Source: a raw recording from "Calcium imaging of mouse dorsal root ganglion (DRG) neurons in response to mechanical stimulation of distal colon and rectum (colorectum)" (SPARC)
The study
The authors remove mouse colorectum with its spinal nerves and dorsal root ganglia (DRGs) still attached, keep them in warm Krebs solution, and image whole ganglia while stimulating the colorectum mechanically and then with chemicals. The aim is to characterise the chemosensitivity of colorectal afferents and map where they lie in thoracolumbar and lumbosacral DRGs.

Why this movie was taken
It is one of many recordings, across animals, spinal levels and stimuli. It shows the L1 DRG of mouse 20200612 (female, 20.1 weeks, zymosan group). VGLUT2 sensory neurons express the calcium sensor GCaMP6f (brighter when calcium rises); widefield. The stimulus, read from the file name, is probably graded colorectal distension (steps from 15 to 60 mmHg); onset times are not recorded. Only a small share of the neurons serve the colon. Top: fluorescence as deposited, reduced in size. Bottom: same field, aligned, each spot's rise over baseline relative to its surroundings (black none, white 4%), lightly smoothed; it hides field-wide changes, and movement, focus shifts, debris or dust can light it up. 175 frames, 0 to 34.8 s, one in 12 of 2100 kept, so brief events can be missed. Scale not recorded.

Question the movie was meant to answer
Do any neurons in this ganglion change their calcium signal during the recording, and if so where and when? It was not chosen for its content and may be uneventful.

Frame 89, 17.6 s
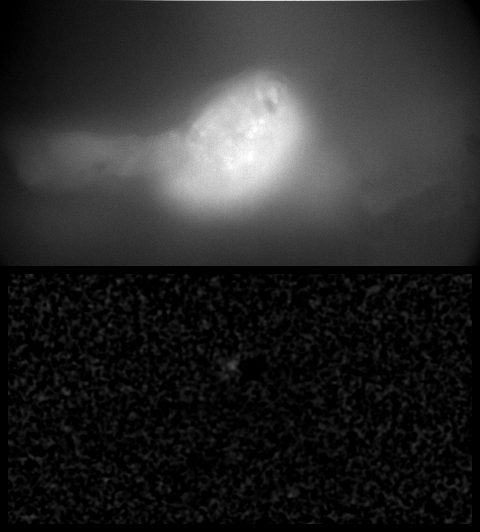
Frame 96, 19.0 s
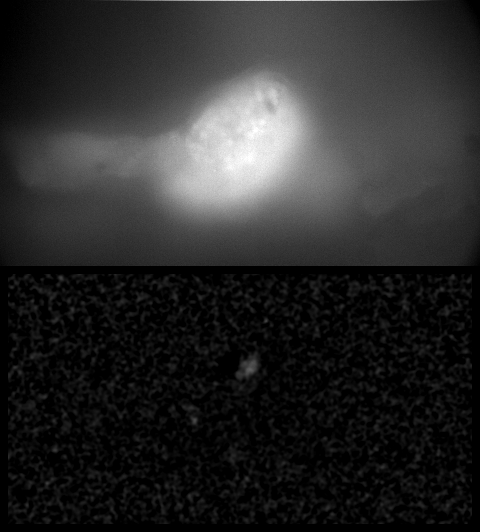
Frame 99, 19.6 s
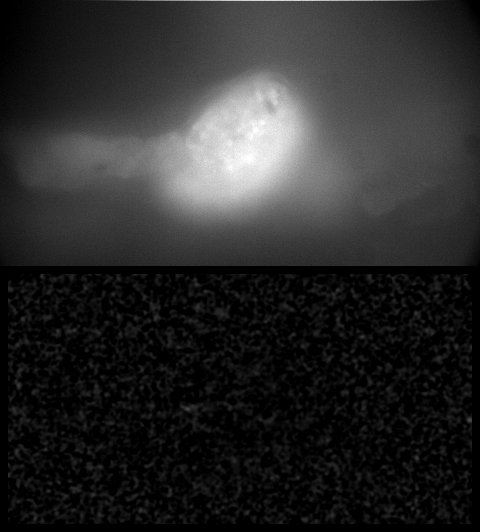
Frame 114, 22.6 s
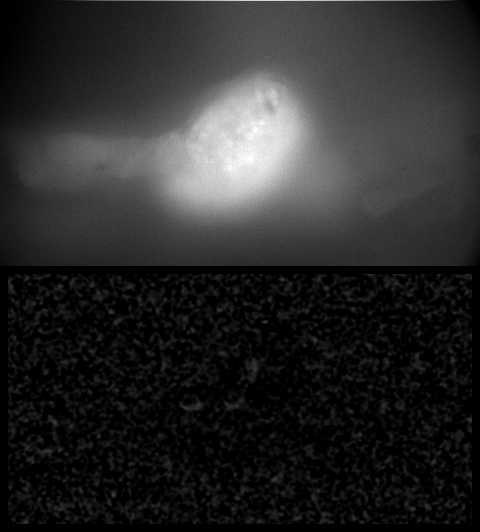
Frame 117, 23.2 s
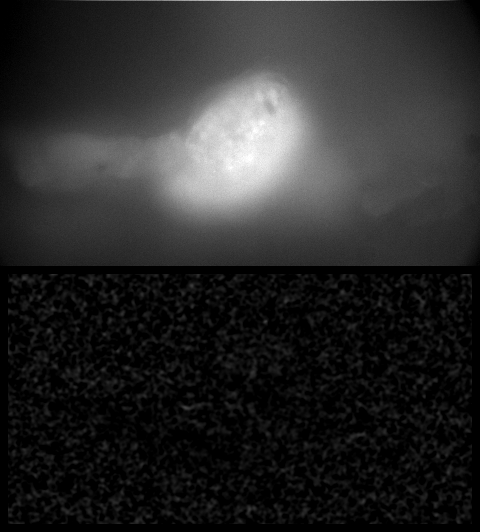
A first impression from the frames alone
One neuron at the bundle margin probably fires just after the second step ends, and perhaps again as the third begins. Seen: a compact spot rises about 1.5% between kept frames at 18.0 s, halves within about 0.4 s and is near baseline by 18.8 s. The ganglion is still and no paired loss lies beside the spot. It pulses again at 19.0-19.2 s, this time while the ganglion slides. Known: GCaMP6f can follow one or a few spikes at this speed. Inference: this is a real neuron. The first pulse came about half a second after the apparent release, so a release response or spontaneous firing are both possible. My notes record flicker at this site in another recording that ignored the steps, which favours spontaneous firing.

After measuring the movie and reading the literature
One sensory neuron may flicker, unrelated to stretching
A cell-sized spot at the edge of a mouse sensory ganglion brightens briefly just after one probable gut stretch ends, but this follows only one of eight releases and weak flashes occur there at other times, so it is more likely one neuron firing on its own, still unproven, than a response to the stretch ending.

What cannot be tested here comes first: there is no full-rate trace, logged pressure, reference channel or nerve block. That the spot is a neuron, that it spiked, and that it did so spontaneously are therefore inferences, and nothing shows that it serves the colon.

What is seen is a real, small brightening. Where the bundle joins the ganglion, a patch about 6 px across starts to brighten at 17.8 s, peaks at 18.0 s about 2-2.5% above its surroundings, about halves in one kept frame and is low, though not flat, by 18.8 s. It is present in single deposited frames before alignment, and has no dark partner. The tissue had jumped at 17.2-17.6 s and was then resting; back near that position later, the spot is absent. A static phantom moved by the measured shifts gives nothing, although a focus change cannot be modelled. The second pulse, at 19.0-19.2 s, coincides with a slide and is only probable.

One event of this strength is not exceptional among hundreds of sites, so recurrence matters. In two of the three other movies of this ganglion, weak spots appear at the same site. Over all three, its largest peaks rise quickly and fall slowly, which only about one in 1,675 overlapping sites matches. Much speaks against leaning hard on that. Only 2 of 4 movies carry the shape; the main movie is ordinary on it (19% of sites do as well) and Lyr2_3s shows nothing. With still-tissue peaks only, the site falls to the top 1.1%. Counts of large peaks are not in excess, and I devised the test after seeing the traces. The best single support is Lyr1_3s, where two flashes follow the end of the shear vibration.

Timing argues against a release response: 1 of 8 step releases is followed by such a flash, and in the second distension movie the strongest flash precedes a release. Shuffling the step times finds no link to releases (p=0.53) or onsets (p=0.67), with low power. Pulses above z 3 at 2 of 8 onsets fall in moving frames.

My reading is sparse firing by one neuron, independent of the steps, at about 55%; noise is the main rival at about 20%. The methods paper reports only evoked firing, with single spikes above 3.5% lasting about 1.3 s; this flash is smaller and briefer. Spontaneous somatic transients after inflammation are already published (PMC11017743). What is left is one unproven further case in a zymosan-group mouse, with no matched control opened and so no evidence of a zymosan effect.

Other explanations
1) Release response: about 6%. For: peak 0.6 s after one release. Against: 1 of 8 step releases; in Lyr2_2d the nearest flash (20.2 s) precedes the release (20.4-20.6 s); mean peak in the second after release is no higher than at random times (circular shift p=0.53).
2) Step-onset response: about 6%. For: z above 3 at the onset frames of 2 of 8 steps (main 19.0-19.2 s, Lyr2_2d 15.8 s) and one frame before another (28.4 s). Against: all are moving frames; circular shift p=0.67. Both timing tests have few steps and low power.
3) Motion, focus or dust: about 13%. For: brightness fell with the release, so focus may have changed; several repeats in Lyr2_2d coincide with movement; a dust crescent lies about 14 px above. Against: phantom null, still tissue at 18.0 s, no paired loss, silent at the same rest position. The phantom cannot model defocus.
4) Noise coincidence: about 20%. For: look-elsewhere, zero net count, Lyr2_3s null, test chosen late. Against: shape in Lyr1_3s, and same-site pulse at 19.2 s.

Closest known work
PMC11017743 (opened, passages; nearest): spontaneous transients in mouse L4 DRG somata after hind-paw inflammation, mostly blocked by lidocaine on the nerve. Same: unprovoked somatic flashes, inflammation model. Differs: in vivo, GCaMP6s, paw, minutes-long recordings, block test. Left as new: only the setting (one site, ex vivo L1, zymosan-group mouse), and that is unproven.
PMC6513768 (opened, passages): same preparation in lumbosacral DRG; single action potentials usually above 3%, baseline in 1-2 s. Differs: evoked responses.
PMC7991386 (opened): same method, L1 included; evoked firing only.
PMC3791392 (opened, passages): ongoing calcium transients in colon afferent endings under maintained stretch; endings, not somata.
PMC4676135, PMC6971316 and PMC5760578 appeared in searches and were not opened.

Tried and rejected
Phase correlation for alignment underestimated movement (about 0.1-0.3 px against up to 1.8), probably held by fixed pattern; replaced by least-squares registration on the ganglion (13 against 19). First panel offset was wrong by 8 rows; a check numbers discarded. Checks ended in script errors. Whole-ganglion extremes are dominated by step-edge movement. Counting >3 sd excursions: net zero in other movies. Asymmetry test: supports, but 2 of 4 movies carry it. Step-timing shuffles: no link found, low power. Positive control: a 3%-peak injected transient is recovered at median z 6.4, 10th percentile 5.1; the real event, 4.4, is smaller.
Processing check: the pulse is in the single deposited frames before alignment, so the display panel's smoothing did not make it; the static phantom is null; there are no duplicate frames. Keeping one frame in 12 can hide or clip events, so rise and decay are only coarsely known; the median baseline can produce small negative values but is symmetric in time.

